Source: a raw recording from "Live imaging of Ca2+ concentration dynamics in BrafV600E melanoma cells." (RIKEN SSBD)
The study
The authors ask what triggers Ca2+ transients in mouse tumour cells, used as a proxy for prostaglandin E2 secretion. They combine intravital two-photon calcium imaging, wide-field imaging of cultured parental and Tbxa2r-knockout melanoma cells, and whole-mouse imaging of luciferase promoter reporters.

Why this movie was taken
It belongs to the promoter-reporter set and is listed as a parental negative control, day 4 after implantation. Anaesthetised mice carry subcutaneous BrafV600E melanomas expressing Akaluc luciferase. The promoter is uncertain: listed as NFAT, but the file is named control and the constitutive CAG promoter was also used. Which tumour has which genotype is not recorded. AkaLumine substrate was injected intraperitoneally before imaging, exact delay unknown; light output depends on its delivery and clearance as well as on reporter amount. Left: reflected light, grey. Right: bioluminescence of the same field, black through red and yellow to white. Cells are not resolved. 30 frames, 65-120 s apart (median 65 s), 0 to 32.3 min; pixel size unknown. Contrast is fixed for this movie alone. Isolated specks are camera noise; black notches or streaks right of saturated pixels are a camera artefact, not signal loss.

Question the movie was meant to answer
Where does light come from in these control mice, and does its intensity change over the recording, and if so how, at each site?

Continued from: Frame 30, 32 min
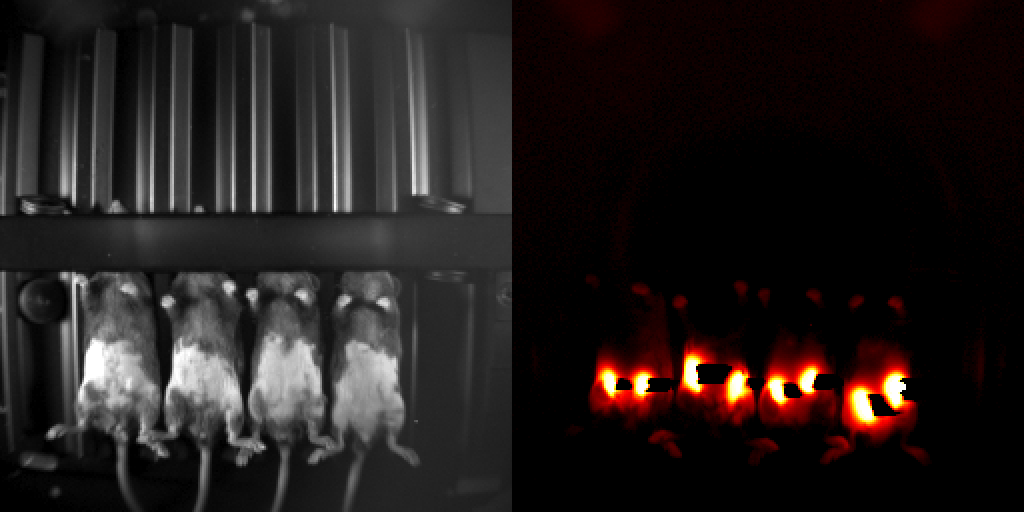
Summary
Melanoma cells implanted on both flanks of four mice carry Akaluc, which oxidises AkaLumine using ATP and oxygen and emits light. Output therefore depends on living cells, enzyme amount and blood-borne substrate. All eight foci emit at 0 min, very unevenly. Light rises steeply in every mouse in the first few minutes, too fast for new enzyme (an NFAT reporter in cultured cells first rises at about 2 h [PMC5855827]) and most simply explained by substrate uptake.

The sites then diverge. The second mouse's brighter tumour peaks at about 8-9 min and the fourth mouse's upper tumour at about 6-10 min. Both then dim to the end, their head-side halos falling by about 60%. The first mouse's outer tumour peaks near 18 min and loses about 20% at its rim, while its partner is nearly level. The fourth mouse's lower tumour plateaus at about 20 min and the third mouse's pair, which clips the camera at 11-13 min, at about 23-27 min. The second mouse's weaker tumour climbs to the ceiling, touching it from about 17 min, and then fluctuates there. The ending is a mixture of falls, plateaus and one fluctuating site.

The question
The movie answers this well for location and partly for time course. The light comes from paired implant sites in all four mice, from 0 to 32 min, with no new source. Paw glow and the faint glow elsewhere rise and fall with the tumours, so they are probably scattered or reflected tumour light. Intensity clearly changes at every site: all tumours rise over the first minutes, five of the eight then hold near a plateau or the camera's ceiling, and three decline, two of them strongly. Clipping hides the cores, so the falls are read from halos and rims. The time courses mainly fit substrate supply and loss; they neither show nor exclude Ca2+-dependent promoter activity, and genotype cannot be assigned.

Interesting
1. Tumours in one animal diverge. In the fourth mouse the upper focus dims from about 12 min while the lower one strengthens, and in the second mouse the brighter tumour falls while its partner climbs. The halos halve in about 15-20 min, faster than the roughly 40-min serum half-life reported for AkaLumine [PMC4911627]. Local substrate or oxygen depletion, or different perfusion, could do this. Confidence in the divergence is high, in its cause low. Shorter exposures, a perfusion dye and a second AkaLumine dose would test it.

2. The third mouse starts dimmest but approaches the others by 22 min, so early brightness may reflect uptake more than reporter amount. Confidence is moderate, limited by clipping. Intravenous substrate, or a co-expressed constitutive luciferase using a different substrate, would separate these.

3. Paired tumours sharing one circulation start very unequal in the second and fourth mice. Surviving cell number, depth, local perfusion or expression could explain it. The inequality is certain, its cause unknown. Excised tumours could be weighed, their melanoma cells counted and Akaluc measured per cell.

